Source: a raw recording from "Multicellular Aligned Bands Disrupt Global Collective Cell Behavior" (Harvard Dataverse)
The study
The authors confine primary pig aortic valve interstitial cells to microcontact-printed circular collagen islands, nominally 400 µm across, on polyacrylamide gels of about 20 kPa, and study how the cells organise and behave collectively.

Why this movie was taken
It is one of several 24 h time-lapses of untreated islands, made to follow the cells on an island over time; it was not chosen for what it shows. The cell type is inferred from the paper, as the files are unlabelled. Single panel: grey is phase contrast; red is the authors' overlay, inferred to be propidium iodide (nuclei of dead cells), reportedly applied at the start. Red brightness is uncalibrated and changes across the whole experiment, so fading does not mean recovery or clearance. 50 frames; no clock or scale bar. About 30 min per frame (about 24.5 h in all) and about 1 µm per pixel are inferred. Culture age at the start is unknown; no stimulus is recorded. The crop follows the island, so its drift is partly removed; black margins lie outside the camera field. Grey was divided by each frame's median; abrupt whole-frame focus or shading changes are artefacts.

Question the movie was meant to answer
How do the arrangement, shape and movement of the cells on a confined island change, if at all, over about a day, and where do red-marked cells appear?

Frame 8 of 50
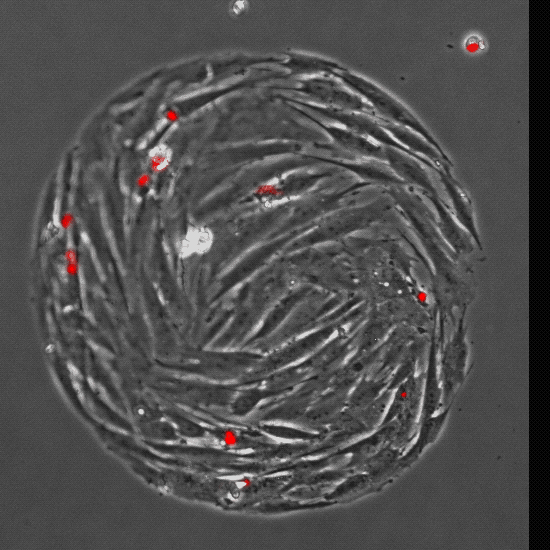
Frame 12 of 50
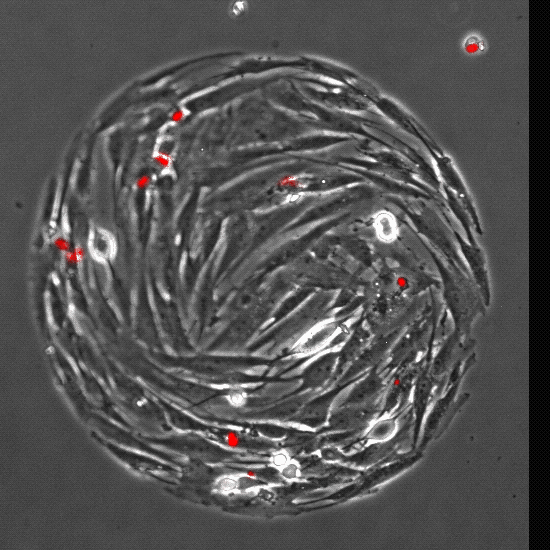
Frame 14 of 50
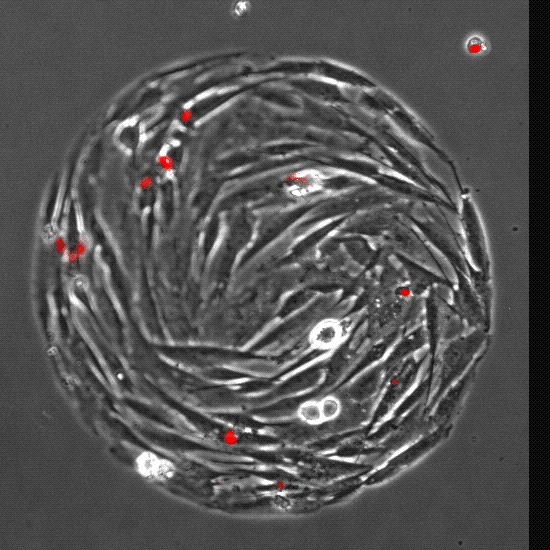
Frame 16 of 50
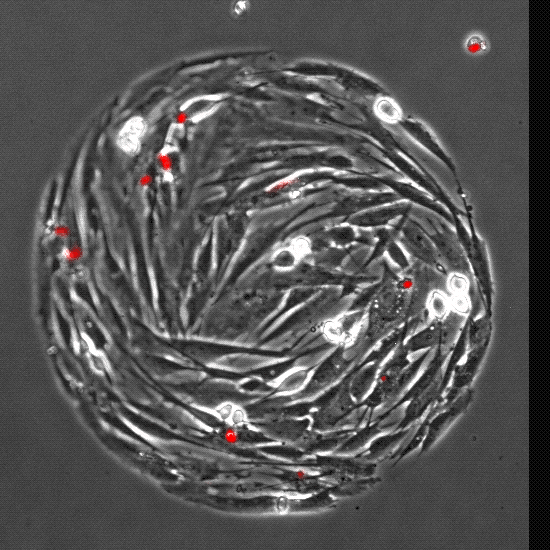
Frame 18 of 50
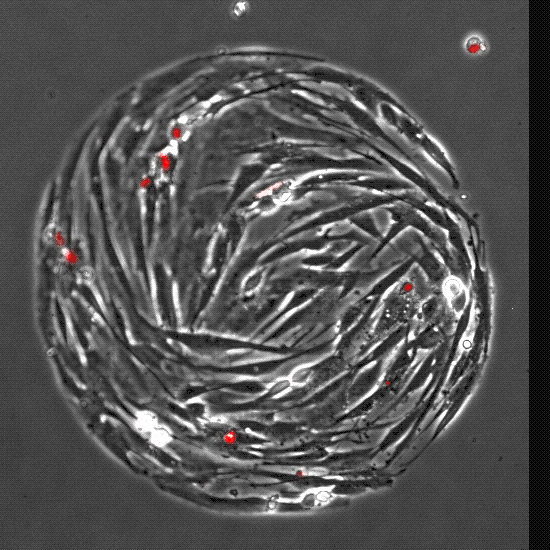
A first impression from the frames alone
Dead material gathers and stays at the right turn. Frames show the right-hand marked body close to the apex of the right turn from about when that turn becomes recognisable to the end. The upper-central dead body starts far away, travels roughly 150 µm (scale inferred), and by about frame 38 is close to the same turn. Small refractile bodies also lie nearby in frames 43-50. In other cell sheets, comet-like half-integer defects concentrate compression, and cells can pile up or die there. Here the right-hand death precedes the clear turn, so the turn did not cause it. The turn may collect passive material, or the dead body may disturb alignment and pin it.

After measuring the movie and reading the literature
Dead cells near a turn: perhaps coincidence
On one round island of heart-valve cells a dead cell stays near a sharp bend in the cell pattern for a day, but only 1 of about 10 tracked dead cells does so, which chance alone would often give, and a second dead cell comes close and then drifts away.

Valve interstitial cells on this island form an oblique central band whose two ends turn into the rim. Each turn is a +1/2 defect, a comet-like point where alignment is undefined. The first reader saw a dead body staying at the right turn and another travelling to it, and suggested collection or pinning. Neither cause can be tested without placed corpses, beads or traction maps, and the indirect tests here do not support gathering.

What is seen: 1 of 10 red-body tracks (8-10 distinct bodies) stays beside a defect, at a median of 36-38 px and a range of 15-62 px. A second is drawn into a streak, moves about 140 px, comes within 30 px at frame 40, and is back at about 65 px by the end. So dead material does not gather and stay. The right defect and the red body are both present in frame 1, so their order cannot be told.

Chance is enough for this. Rotating the body pattern around the island gives an equally close lasting pair in about 31% of rotations, and 2 bodies ever within 45 px compares with 2.6 expected. In three other islands, 0 of 22 bodies lasts near a defect in frames 1-20. Granules are commoner around the right defect, but already by 1.8 times in frames 1-9 and still by 1.6 times in frames 38-50. There is no net inward motion there late.

Several measurements go the other way. In island 3-1 one faint dead body lies 13-40 px from a lower-left defect in frames 36-40, after being in that area since frame 1. From frame 21 the right defect is steadier than the left, 11.9 against 18.3 px, although it is less steady early and overall. Early inward motion was positive at both defects, and at the left above every comparison position. The right body does not closely follow nearby texture, so carriage by neighbours is measured only for the upper body. Strict pinning is still unlikely, because the defect moves about 74 px, passing the body, while the body moves about 46 px in another direction.

Two lasting +1/2 defects are expected for spindle cells in a disc (PMC8767198), and stationary ones are known without corpses (PMC10019763). Chance nearness is therefore my best explanation, at about 65%; a corpse or its neighbour biasing where a defect settles stays open.

Limits: one island has usable red late, red vanishes in frames 21-25, scale and interval are inferred, defect positions depend on smoothing, and the source paper could not be read.

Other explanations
(a) The +1/2 core collects passive material: about 15%. For: the upper body's approach, granule enrichment at R, early inward motion at both defects. Against: the upper body leaves, relative enrichment does not clearly grow, no late inward motion.

(b) The dead body, or the weakly aligned cell around it, biases where the defect sits: about 15%. For: the pair lasts; in island 3-1 a body was in the area before a steady late defect was detected near it. Against: two +1/2 defects are expected in a disc without corpses; most persistent defects have no known body beside them, though fading red makes that incomplete.

(c) Strict pinning of the defect by the body: about 5%. For: R is steadier than L from frame 21. Against: R moves about 74 px past the body, early R is less steady than L, and L with no body (nearest median 98 px) persists all movie.

(d) The defect caused the death: cannot be told, as the body is red in frame 1.

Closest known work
Nearest opened: PMC8767198, which cites Duclos et al. for two reproducible defects of spindle cells in a small disc. Same: two lasting +1/2 defects in a disc. Differs: no corpses.

PMC10019763 (opened): some +1/2 defects in myoblast sheets become stationary through secreted matrix, and living cells accumulate there. Differs: not debris, not confined discs.

PMC12247727 (opened): glioma cultures, apoptosis signal about 33% lower at +1/2 heads and 30% higher at -1/2. Differs: where cells die, not where corpses go.

PMC10372565 (opened): fibroblasts on ridges, density changes at +1 defects without collective inward flow.

PMC5712531 (opened, only the abstract passage returned): fibroblasts can engulf dead cells.

What is left as new: nothing established. No paper on corpses collected at, or pinning, such a defect was found.

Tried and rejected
Gathering: rotated-body nulls, granule counts and inward flow gave no support late, with mixed early signals. Pinning: steadiness with and without a near body and step correlation gave mixed results. The granule count can find enrichment, since it did; the flow test is noisy and could miss a weak effect. My earlier statements that the body 'fails to follow' R, that L is simply 'as steady or steadier', and that the finding repeats in 0 of 3 movies were too strong and are corrected here. So was 'artefact': the bodies and defects are real, the gathering is not shown.

